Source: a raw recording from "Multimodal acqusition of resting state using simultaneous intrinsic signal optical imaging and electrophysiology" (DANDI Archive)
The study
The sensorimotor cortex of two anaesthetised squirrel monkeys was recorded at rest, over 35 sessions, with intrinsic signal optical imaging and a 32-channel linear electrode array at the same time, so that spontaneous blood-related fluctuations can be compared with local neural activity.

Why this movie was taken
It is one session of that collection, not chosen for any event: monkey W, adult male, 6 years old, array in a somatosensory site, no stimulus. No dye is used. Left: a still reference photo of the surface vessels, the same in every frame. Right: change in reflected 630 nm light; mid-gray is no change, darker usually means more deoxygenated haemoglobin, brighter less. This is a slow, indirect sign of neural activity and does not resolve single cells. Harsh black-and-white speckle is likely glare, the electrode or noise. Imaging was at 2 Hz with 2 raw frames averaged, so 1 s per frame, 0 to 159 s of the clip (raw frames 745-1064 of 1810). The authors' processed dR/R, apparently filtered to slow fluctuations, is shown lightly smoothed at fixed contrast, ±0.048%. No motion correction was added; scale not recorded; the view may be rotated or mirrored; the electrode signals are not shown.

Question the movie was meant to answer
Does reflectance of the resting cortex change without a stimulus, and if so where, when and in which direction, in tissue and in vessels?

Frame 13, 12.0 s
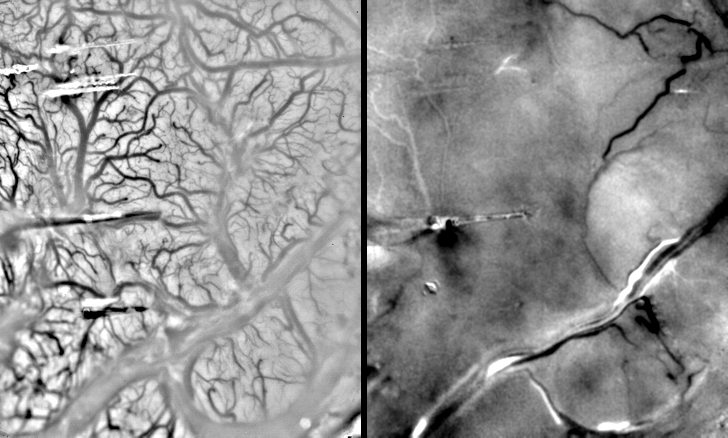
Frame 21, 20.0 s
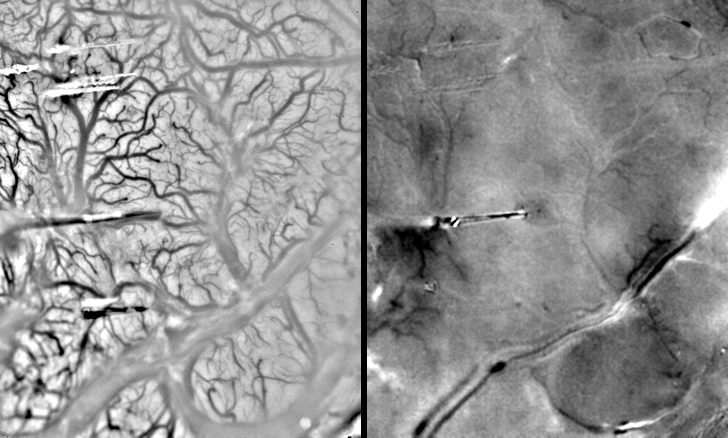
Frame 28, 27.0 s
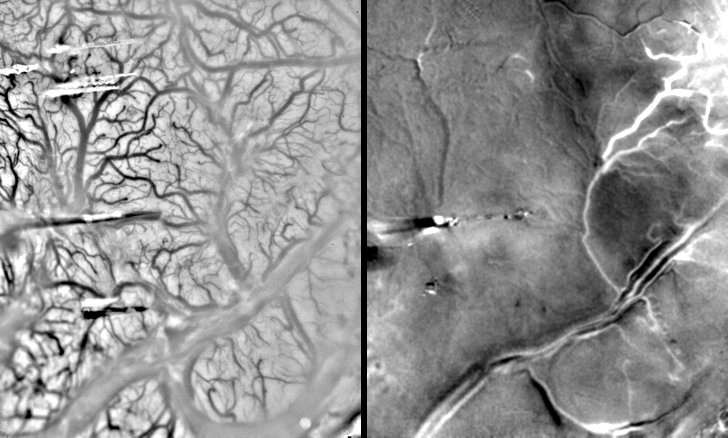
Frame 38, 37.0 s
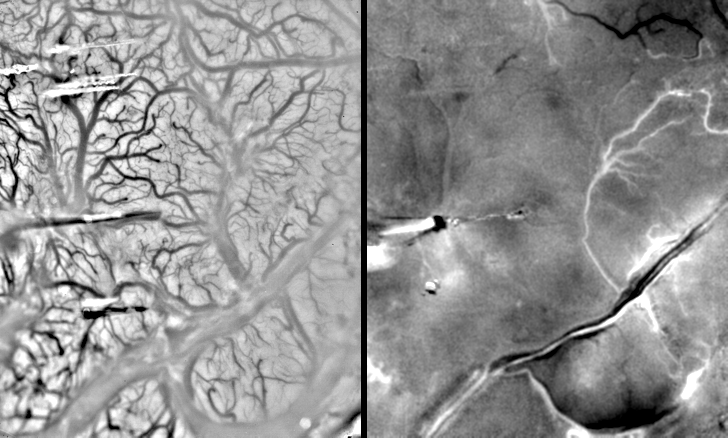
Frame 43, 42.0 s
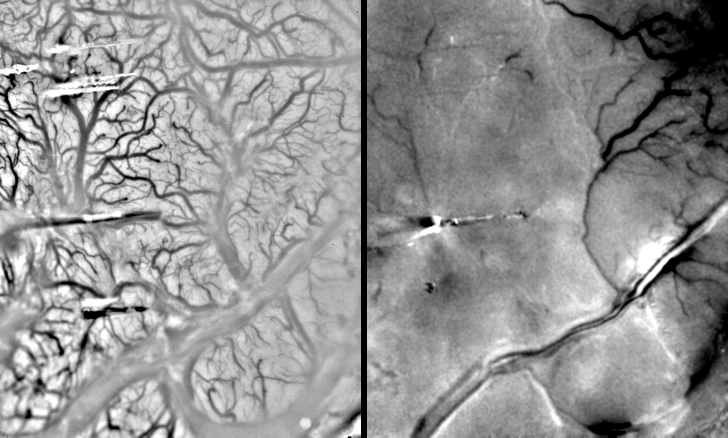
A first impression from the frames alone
Two vessel systems meet at one point but carry opposite signals in repeated episodes. The feeder is dark beside a bright comb at 9 s and again at 154 s, thin and dark at 122-123 s with the comb bright, and bright beside a dark comb at 134-136 s. The feeder's signal stops at the convergence each time. The branch from the field edge instead swings with the comb at 36, 117 and 148 s. Inference: what the notes partly treat as one drainage tree may be an artery overlying or paired with a venous branch, in which case the feeder's changes report arterial calibre or volume. The average two-second lead would then be an upstream supply effect, not transit of venous blood.

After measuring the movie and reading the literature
Merging brain veins carry briefly opposite blood signals
At one vessel junction on a resting monkey's brain, one branch briefly looks dark while its neighbour looks bright, which fits small veins draining different patches and merging better than it fits an artery beside a vein, although vessel type was not measured directly.

What would settle artery against vein (two wavelengths, angiography, diameter, flow direction) cannot be run on this movie, so vessel type here is inferred.

At a junction on the right of the field, a long feeder meets a comb of fine branches and both lead to a curved trunk. The first reader saw opposite signals and suggested that the feeder might be an artery. The opposition is real: dark feeder and bright comb at 9, 122 and 154 s, the reverse at 134-136 s. It is also brief, in 10% of usable frames, with r = 0.82 overall. The anatomy was misread. The edge branch joins the feeder before the comb and shares about 78 px with it; when the edge branch 'swings with the comb', that shared segment is bright too. The claim that the feeder's signal always ends at the junction fails by eye (also rec_16217874), though feeder-specific signal in the main trunk is statistically marginal.

The main evidence is how signals combine. In 2 of 2 movies measured, the shared segment is close to the sum of feeder and edge branch, each adding more than every time-shifted control. Feeder weight is highest in the core. One clear core-and-rim transition was seen in each movie. Independent signals that merge downstream suggest converging flow, hence veins; an artery dividing into branches should do the reverse.

Several measurements are unhelpful or contrary. Sign changes reach the junction end later in 5 of 6 chosen events, which is within chance, and one runs backwards. The lower-right rim is faint and matches the comb as well as the edge branch. The edge weight rises again on the far side. In rec_16217874 feeder and comb mostly agree (r = 0.70).

Processing matters. Pair-averaging, slow filtering and clipping blur lags and amplitudes, and an unknown baseline or global-signal removal could set signs and deepen anticorrelation. They should not make two branches add uniquely in their common segment.

All positive evidence is one junction in one monkey; the second monkey's movie and rec_16217881 were not testable. Neural cause is untested.

The record reports none of this, and no paper was found. The nearest opened paper, PMC6756514, treats deoxyhaemoglobin fluctuations as a contrast agent in human fMRI. What is left is a dye-free view of two tributaries merging in one surface vessel. Unmixed venous streams are textbook in dye angiography, so this is probably an ordinary effect in a new setting.

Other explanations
1. Feeder is an artery with changing calibre or volume (first reader), about 8%. For: it sometimes precedes the trunk and differs in sign. Against: it carries a second signal entering from the edge branch, whereas a distributing artery would pass one parent signal to its branches; it runs on visibly into the trunk in rec_16217874. The core-filling profile is weak evidence, because a calibre change in a 3-5 px vessel would blur into the core. A crossing vessel of similar reference darkness (-61 against -74) fluctuates about six times less (0.0047 against 0.0281); its arterial identity is assumed and its automatic trace was uneven, so this is rough.
2. An artery overlies a separate vein in the same segment, about 6%. For: no depth or colour; core-and-rim would look similar. Against: the core can be followed up the feeder and the rim up the edge branch, and the reference shows one vessel.
3. Processing or motion, about 4% for the additive pattern. Unknown baseline or global-signal removal could set the sign and exaggerate anticorrelation, including r = -0.31 in rec_16217862. It would not make two branch traces add uniquely in their common segment. Motion gives paired edges of opposite sign, not a symmetric core; parallel stripes in rec_16217874 could be motion.
4. One venous system with a pure delay, about 2%. Against: both branches add unique variance, and no lag from -4 to +5 s gives a positive feeder-comb r in rec_16217862.

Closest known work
Nearest opened: PMC6756514 (passages), human BOLD low-frequency lag, with deoxyhaemoglobin as a 'virtual contrast agent'. Same: slow deoxyhaemoglobin fluctuations used to follow vessels. Differs: fMRI scale, no individual vein streams. What is left as new: seeing, without dye, two tributaries' spontaneous signals combine in one cortical surface vessel, at one junction in one monkey. PMC11931294 (passages opened): optical imaging of pial arteries, veins and draining veins in awake mice; locomotion-evoked total haemoglobin, no confluence. PMC3502464 (opened for laminar/stream/mixing): rabbit retinal venous oximetry; the passage returned says nothing on streams. PMC6503071, PMC4735796 (search entries only): simulations of converging microvessels. Lamellar venous filling in fluorescein angiography is established knowledge, recalled, not found in these searches.

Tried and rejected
First hand-drawn paths missed the vessel core and gave banded kymographs; replaced by paths snapped to the variance ridge. Lags along the shared segment and trunk, measured from the start of each, were only 0.3-0.45 s, too small to prove flow. Free-lag trunk regressions were unstable because shared segment and comb are collinear; only the fixed-lag shift-null test is relied on, and it is marginal. Trunk weights in rec_16217862 and rec_16217874 have no shift null and are not used as proof. Diameter and speed were not attempted: processed dR/R and no scale. An earlier draft said three of six timing events ran toward the junction; the listed values give five of six, one reversed.

